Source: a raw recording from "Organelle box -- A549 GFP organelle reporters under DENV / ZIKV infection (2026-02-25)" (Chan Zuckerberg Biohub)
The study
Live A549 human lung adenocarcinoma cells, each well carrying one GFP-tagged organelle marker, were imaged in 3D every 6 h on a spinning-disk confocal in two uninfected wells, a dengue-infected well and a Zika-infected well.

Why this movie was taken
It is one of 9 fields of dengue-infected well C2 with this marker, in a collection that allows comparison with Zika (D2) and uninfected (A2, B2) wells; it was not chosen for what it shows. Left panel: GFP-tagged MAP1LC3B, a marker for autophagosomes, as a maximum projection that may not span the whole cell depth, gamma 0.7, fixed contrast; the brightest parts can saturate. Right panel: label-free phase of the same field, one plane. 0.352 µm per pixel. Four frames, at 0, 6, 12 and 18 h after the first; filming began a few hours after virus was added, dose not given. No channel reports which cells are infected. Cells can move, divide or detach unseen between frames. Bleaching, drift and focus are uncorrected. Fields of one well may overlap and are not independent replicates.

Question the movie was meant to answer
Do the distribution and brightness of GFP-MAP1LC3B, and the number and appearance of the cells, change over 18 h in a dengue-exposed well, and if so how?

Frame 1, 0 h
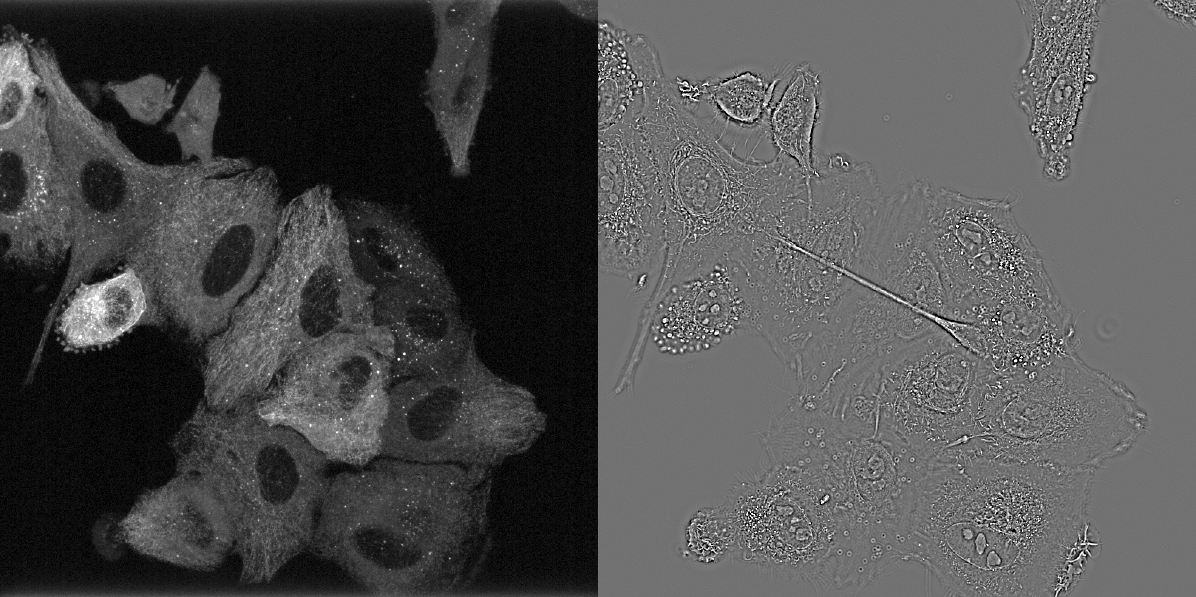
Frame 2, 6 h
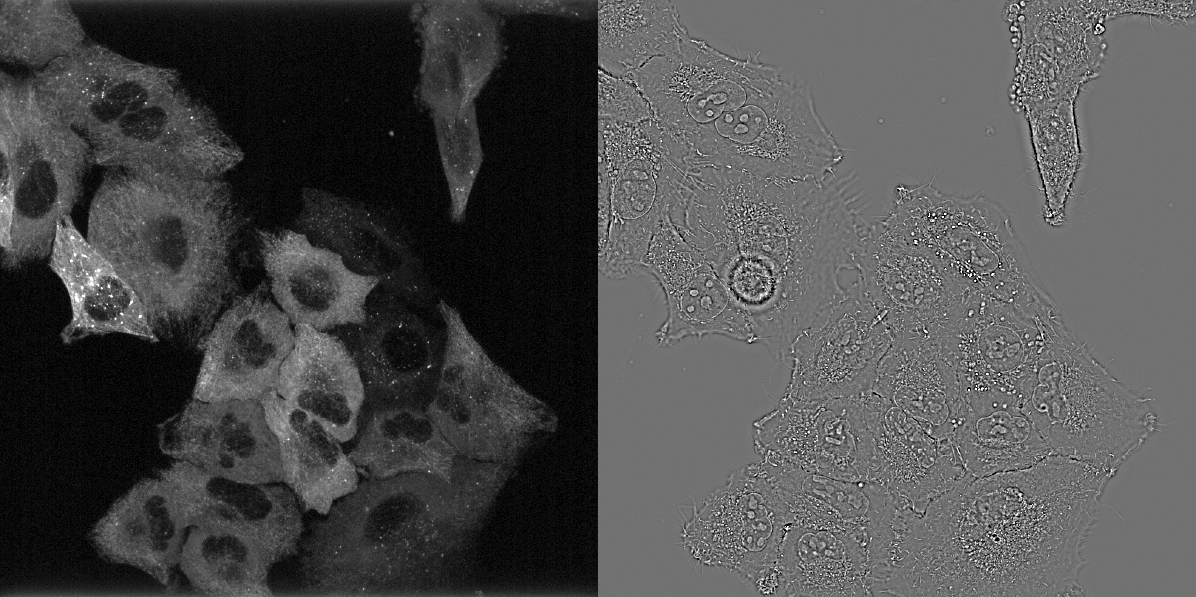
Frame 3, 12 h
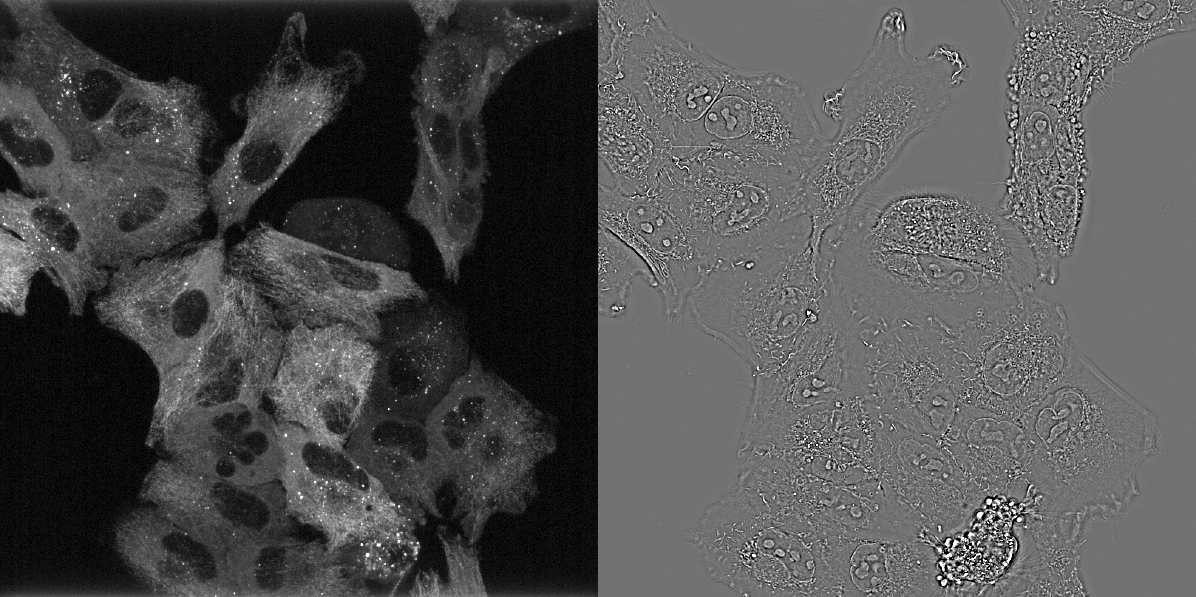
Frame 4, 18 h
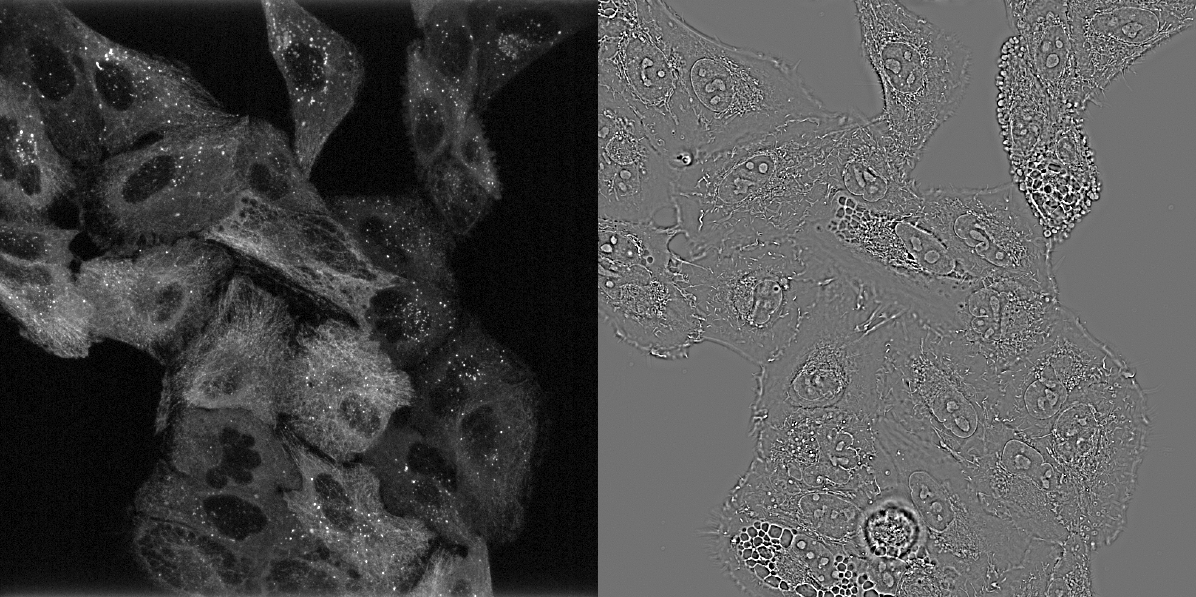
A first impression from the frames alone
Packed vacuoles fill three separate cells within one 6 h interval. At 18 h these cells contain foam-like, phase-distinct compartments that none showed clearly at 12 h, while neighbours look ordinary. One of the cells is bright and two are dim for GFP-LC3B, so reporter overexpression alone is a poor explanation. My inference is a cell-autonomous switch in membrane or fluid handling, such as swollen endolysosomes, macropinosomes or dilated ER, possibly at a late stage of infection. Zika-type vacuolation is known in other cells, but infection cannot be assigned here and culture or light stress could contribute.

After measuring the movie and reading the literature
Fluid vacuoles fill some cells in dengue well
By 18 hours of filming, three or four lung cells in one dengue-exposed field were packed with fluid-like bubbles; such cells were clear in 2 of 3 dengue fields, arguable in the third and in one Zika field, and not seen in 2 uninfected fields, but no test shows that infection caused them.

No test here can say that the vacuolated cells are infected or what the vacuoles are: there is no infection, ER, lysosome or fluid-uptake marker, no blind scoring, and one dengue well.

What is seen is firm. At 18 h, three sites in this field (three or four cells) are packed with compartments a few micrometres wide, dark inside with bright walls in phase. At 3 of 3 sites the cells look ordinary at 6 and 12 h, though same-cell identity is inferred. Clustered dark compartments numbered 0, 0, 7 and 39 over the frames; a stricter detector gave 1, 3, 2 and 22. The 7 at 12 h were not mapped.

Projection, single-plane phase and 6 h sampling could distort this. They are unlikely to have made the vacuoles: in the four DENV_2 sites and in DENV_6, independent GFP matches phase texture (0.17 to 0.48, against 0.00 to 0.08 in ordinary patches). They could have hidden earlier vacuoles outside the imaged depth, so onset between 12 and 18 h is the reading of these planes only. A direct GFP inside/rim ratio was inconsistent, even 1.08 in the strip. Exclusion of GFP suggests watery contents without a bright LC3 coat.

Repetition is partial. One of two other dengue fields has a clear foam cell by eye and detector. The other has one large-vacuole cell by eye only; both detectors and the GFP check fail to separate it from controls. The one Zika field has polygonal or perinuclear compartments by eye, not true foam. No foam cell was seen in 2 of 2 uninfected fields, although one has a small dark cluster. A dengue cell with a few vacuoles from 0 to 12 h shows that small vacuoles are not confined to 18 h.

I put infection-linked vacuolation at about 50% and well or culture stress at about 35%. Dilated ER is plausible, since Zika is reported to cause ER-derived vacuoles and dengue triggers the unfolded protein response in A549, but endolysosomes or macropinosomes fit equally well. 'Switch' is unsupported: sampling only brackets the change.

The record has no paper. The nearest opened dengue report shows vacuolized glioblastoma cells by electron microscopy; monocyte vacuolation is also in print. The main Zika paper could not be opened. What remains new is a live label-free time bracket in A549. Blind scoring of all 36 fields, and of the ER-marker line, is the next test.

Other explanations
1. Well, culture, plating or light stress without viral cause: about 35%. For: one well per virus; two control fields of 18 cannot exclude a rare spontaneous cell; A2 has a small dark cluster. Against: 0 of 2 uninfected fields show foam on the same imaging schedule.

2. GFP-LC3B overexpression: about 5%. Affected cells span bright and dim levels and control wells carry the same reporter.

3. Vacuoles already present at 12 h but outside the phase plane or the projection depth, so that the onset is not real: about 8%. The 12 h GFP projection shows no voids, but it may not span the cell.

4. Phase-reconstruction artefact, lipid droplets or surface blebs: about 2%. GFP texture matches phase in 5 of 6 tested foam sites; interiors are dark, unlike the bright edge beads.

On the source compartment, swollen endolysosomes or macropinosomes are as likely as ER; A549 can make macropinosome vacuoles after a drug (abstract; passages).

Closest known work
Nearest opened, for dengue: PMC10476378 (passages read): dengue-3 in U251 glioblastoma, several vacuolized cells and hypertrophic ER by EM, attributed to apoptosis. Same: vacuolated dengue-exposed human cells. Differs: fixed EM, confirmed infection, other cell type. What is left as new: only a live, label-free bracket on timing in A549.

Nearest for phenotype: PMC6971992 (review, passages read): extensive ER-derived vacuoles in Zika-infected cells by time-lapse and EM, then paraptosis-like death; it cites Monel 2017, PMC5470047, which I tried and could not open, so a dengue comparison there is not excluded.

PMC9555206 (passages read): Zika vacuoles in neural progenitors; states that Monel used HeLa, fibroblasts and astrocytes.
PMC7508361 (passages read): Zika myoblasts, strong vacuolization by EM at 48 h; says it is unclear whether paraptosis is general.
PMC8121593 (passages read): dengue exposure vacuolates blood monocytes, 82.5% vs 24.1% at 24 h, TNF-linked.
PMC2045667 (passages read): dengue activates the unfolded protein response in A549; matched passages report no vacuoles.
PMC11496782 (JEV section read): label-free live JEV-infected Vero; dark ovals are NS3/KDEL-positive convoluted membranes, not packed fluid vacuoles.
PMC11721386 (passage read): virions in dilated ER cisternae.
PMC9267113 (passages read): drug-induced vacuoles in A549.

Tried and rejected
Detectors A and B on all six fields: they find the clear foam cells in DENV_2 and (A) DENV_6, but miss the polygonal vacuoles of DENV_5 and Zika, so their zeros in controls do not by themselves show absence. GFP inside/rim ratio: inconsistent, ran against exclusion in the strip (1.08), and was replaced by the shift-null correlation, which DENV_5 failed. Dropped from the first version: Zika and DENV_5 as firm repeats, ER as the favoured source, and any statement about synchrony or what precedes cell detachment. Not run: blind scoring, total cell counts, mapping of the 12 h hits.

